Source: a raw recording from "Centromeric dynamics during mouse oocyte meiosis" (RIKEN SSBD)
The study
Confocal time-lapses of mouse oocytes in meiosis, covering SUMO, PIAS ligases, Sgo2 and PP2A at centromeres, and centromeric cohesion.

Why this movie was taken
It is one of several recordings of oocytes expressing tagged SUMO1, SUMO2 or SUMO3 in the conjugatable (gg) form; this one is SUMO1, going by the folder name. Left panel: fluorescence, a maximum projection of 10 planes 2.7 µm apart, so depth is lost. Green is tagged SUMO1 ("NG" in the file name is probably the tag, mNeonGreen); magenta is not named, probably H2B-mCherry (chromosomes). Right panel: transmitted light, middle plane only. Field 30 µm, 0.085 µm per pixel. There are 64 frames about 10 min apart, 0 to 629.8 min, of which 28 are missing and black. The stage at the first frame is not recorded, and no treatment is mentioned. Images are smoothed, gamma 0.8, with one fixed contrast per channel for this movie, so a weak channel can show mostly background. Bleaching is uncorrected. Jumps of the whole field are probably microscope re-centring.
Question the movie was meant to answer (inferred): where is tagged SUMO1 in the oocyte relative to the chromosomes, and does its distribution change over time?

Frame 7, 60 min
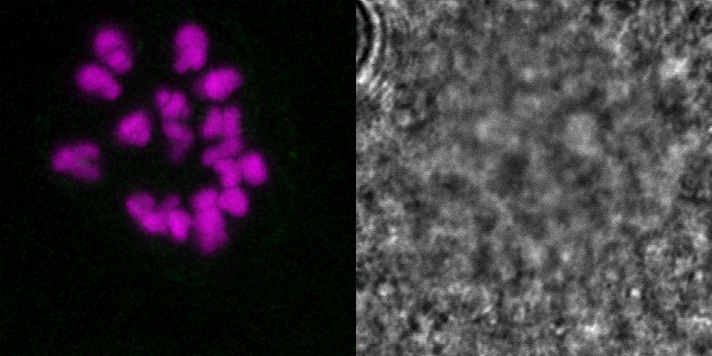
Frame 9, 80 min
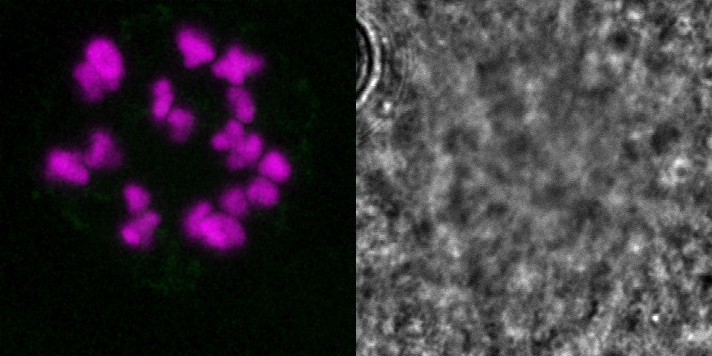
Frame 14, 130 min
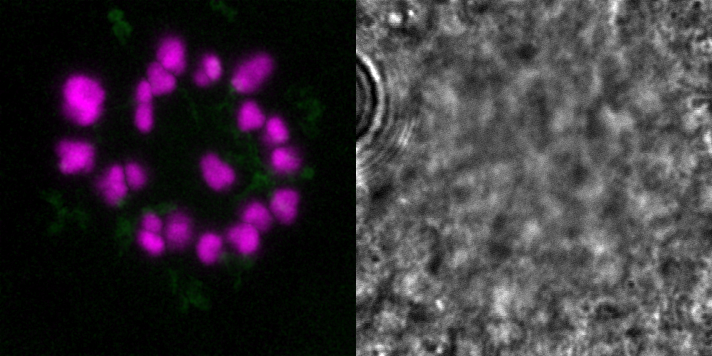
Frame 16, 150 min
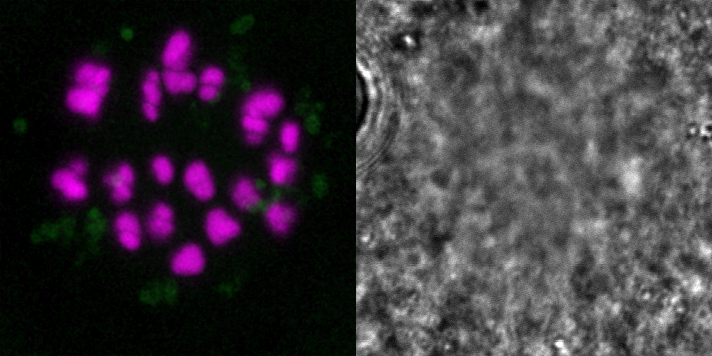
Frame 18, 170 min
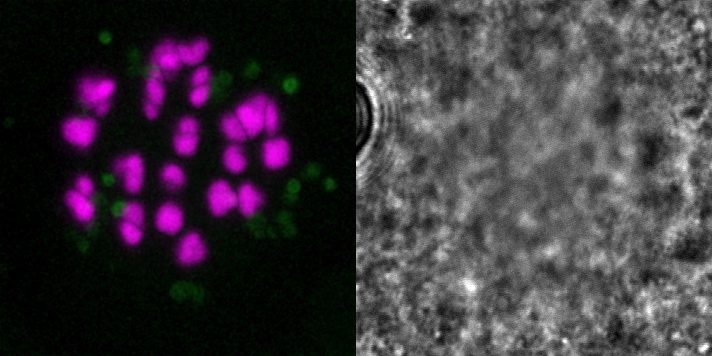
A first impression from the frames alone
SUMO1 at the former nuclear territory appears to mature into round, hollow-looking bodies that later vanish. Seen: SUMO1 forms a faint nuclear-sized outline (60-80 min), then clumps and strands (130 min), then rounded bodies about 1-2 µm wide, several with a paler centre (170-210 min). One remains at 270 min and none at 320 min. Known: SUMO1 modifies RanGAP1 at nuclear pores, and SUMO1-RanGAP1 can sit on annulate lamellae. Inference: envelope or pore remnants may round up into membrane stacks or vesicles, or protein condensates with a SUMO1 shell may form. The paler centres argue against simple solid aggregates. Continuity between the outline and the bodies crosses missing frames and was not tracked.

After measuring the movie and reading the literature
SUMO1 bodies form at the old nuclear boundary
In four of four mouse eggs carrying fluorescent SUMO1, signal gathered into patches, strands or round bodies about 1-2 µm wide near the old nuclear boundary after the nucleus opened and was later gone from view; what the bodies are made of, and whether they dissolve or drift out of view, is untested.

After the mouse oocyte's nucleus breaks down, something carrying tagged SUMO1 stays organised at its former boundary. What it is was not tested: no membrane, pore or RanGAP1 marker and no non-conjugatable SUMO1 was available.

In L7 the folded, bright nucleus at 0 min loses most rim signal by 20-40 min, judged by eye. An outline appears at 60-80 min, knobbed strands at 130 min, round bodies at 170-220 min, one body at 270 min and none at 320 min. Off-chromosome signal rises from 6-61 units (60-80 min) to 641 (170 min) and falls to 25 (270 min) without a matching rise in the field median. Bodies were absent from view by 320 min, and anaphase fell between 430 and 450 min in the supplied frames; this interval was timed only in L7.

Links between adjacent frames exceed rotated controls clearly for 15-16 and 22-23, weakly for 14-15 and 18-19. The outline-to-strand step is in missing frames. Shells are real but few: 10 of 94 detections, 6 of 11 among the largest, none in L1.

Bodies occur in 4 of 4 SUMO1 oocytes; the outline-to-body series is seen in 2 of 4, because L1 lacks frames 6-17 and L3 is weak and cut by the field. The SUMO2 oocyte lacks them. The SUMO3 oocyte lacks the strands but has one compact body and faint peripheral patches, with frames missing, so selectivity for SUMO1 is only suggestive.

Could the display have made this? Maximum projection hides depth: it can place bodies over chromosomes, fill in small shells, and hide exit from the imaged volume. It cannot readily create off-chromosome strands and bodies. Missing frames could hide other steps. Outward drift of up to about 1 µm per link, and bodies near the edge, mean that some loss may be exit rather than dissolution.

The likeliest reading (about 55%) is pore-rich envelope or annulate-lamella-like membrane with SUMO1-RanGAP1. The nearest opened paper, PMC4671610, places SUMO1-RanGAP1 on both pore types in cell lines, and PMC9194678 shows nuclear-membrane SUMO1 surviving E1 inhibition in oocytes. Against it, pores and annulate lamellae disassemble in M phase and worm Nup foci dissolve then. Condensates and overexpression are live rivals.

The source paper could not be read. Searches found the ingredients but not this sequence in mouse oocytes, which leaves the timed sequence as the new part.

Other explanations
1. Protein condensate, nucleoporin- or PML-like, with or without a SUMO shell: about 20%. For: round, most not resolved as hollow, short-lived; PML core-shell bodies form in mouse oocytes when PML is expressed. Against: first seen as outline and strands.
2. Overexpression or tag aggregation as the main cause: about 15%. For: all four oocytes express exogenous SUMO1; no non-conjugatable control; SUMO3 also made a compact body. Against: SUMO2 (1 movie) did not, and the boundary-first pattern. It may enhance a real structure.
3. Leftover germinal-vesicle nuclear bodies: about 5% for the peripheral bodies. They do explain bright early foci among chromosomes (L5 frames 3-8, L7 frame 5) and possibly the SUMO3 body.
4. Imaging artefact as the source of the bodies: under 5%. Most body area lies off the chromosomes. Magenta is mildly raised in the bodies (2.5-3.6 against 1.1-1.6; green 20-28 against 3-4), compatible with crosstalk or chromosome haze but not excluding a little chromatin marker. L7 bodies are unsaturated.
5. Loss by leaving the volume rather than dissolving: open. The outward drift above supports it, and the L5 drop from 1976 to 714 in 10 min (frames 18-19) coincides with outward motion and a 0.9 µm field shift. Against: L5 frames 22-25 show no outward drift (+0.04 to -0.11 µm, though those links include background objects) while excess falls from 527 to 215 (frames 23-25).
6. Endolysosome or autophagosome: low; shells fit, an outline origin does not.

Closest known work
Nearest opened: PMC4671610 (passages): SUMO1-RanGAP1 on nuclear and annulate-lamella pores via RanBP2/Ubc9. Same: the likely substrate. Differs: cell lines, and the text says both pore types disassemble at mitotic onset. Left as new: a timed boundary-strand-body sequence of SUMO1-tag in mouse oocyte prometaphase I.
PMC9194678 (opened, passages): SUMO1 staining in mouse oocytes, nuclear-membrane pool under E1 inhibition; no live post-breakdown sequence in passages read.
PMC10308366 (opened, passages): C. elegans oocyte Nup condensates; dissolve in M phase, opposite timing.
PMC7028370 (opened, passages): starfish oocyte envelope sorts into pore-dense round bodies 200-500 nm and a tubular-vesicular network; earlier, smaller, no SUMO1.
PMC13180977 (opened, passages): RanBP2-driven annulate lamellae in somatic cells, G1.
PMC11503394 (opened, passages; review): Nup160 and lamins in maturing mouse oocytes; no such bodies in passages read.
PMC8206635 (opened, passages; review): SUMO in oocytes; none.
PMC3637269 (not opened, abstract): ER ring around the MI spindle in live mouse oocytes.
PMC12246119 (not opened, abstract): RanBP2/SUMO1-RanGAP1/Ubc9 complex stays intact in mitosis at kinetochores and spindles.

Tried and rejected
- Chromosome bleed-through, saturation or general brightening as the cause in L7: rejected. L5 reaches 255 in some frames.
- Widespread hollowness: not supported (10 of 94 detections). The SUMO2/3 comparison (0 of 5, 0 of 8) is uninformative because no object there reached 1.5 µm.
- Full persistence of a bright envelope: unlikely by eye, rim faint at 20-40 min; no rim-only measurement.
- Exit from the field as the cause of loss: NOT rejected.
- L1 and L5 link tests used a low threshold that admits background objects; L1 23-24 was near chance (10 against 8.1). Not relied on as positive evidence.
- Late green rods or edge signals (L7 frames 50, 55, 56; L1 46-54) were not counted as the same thing.

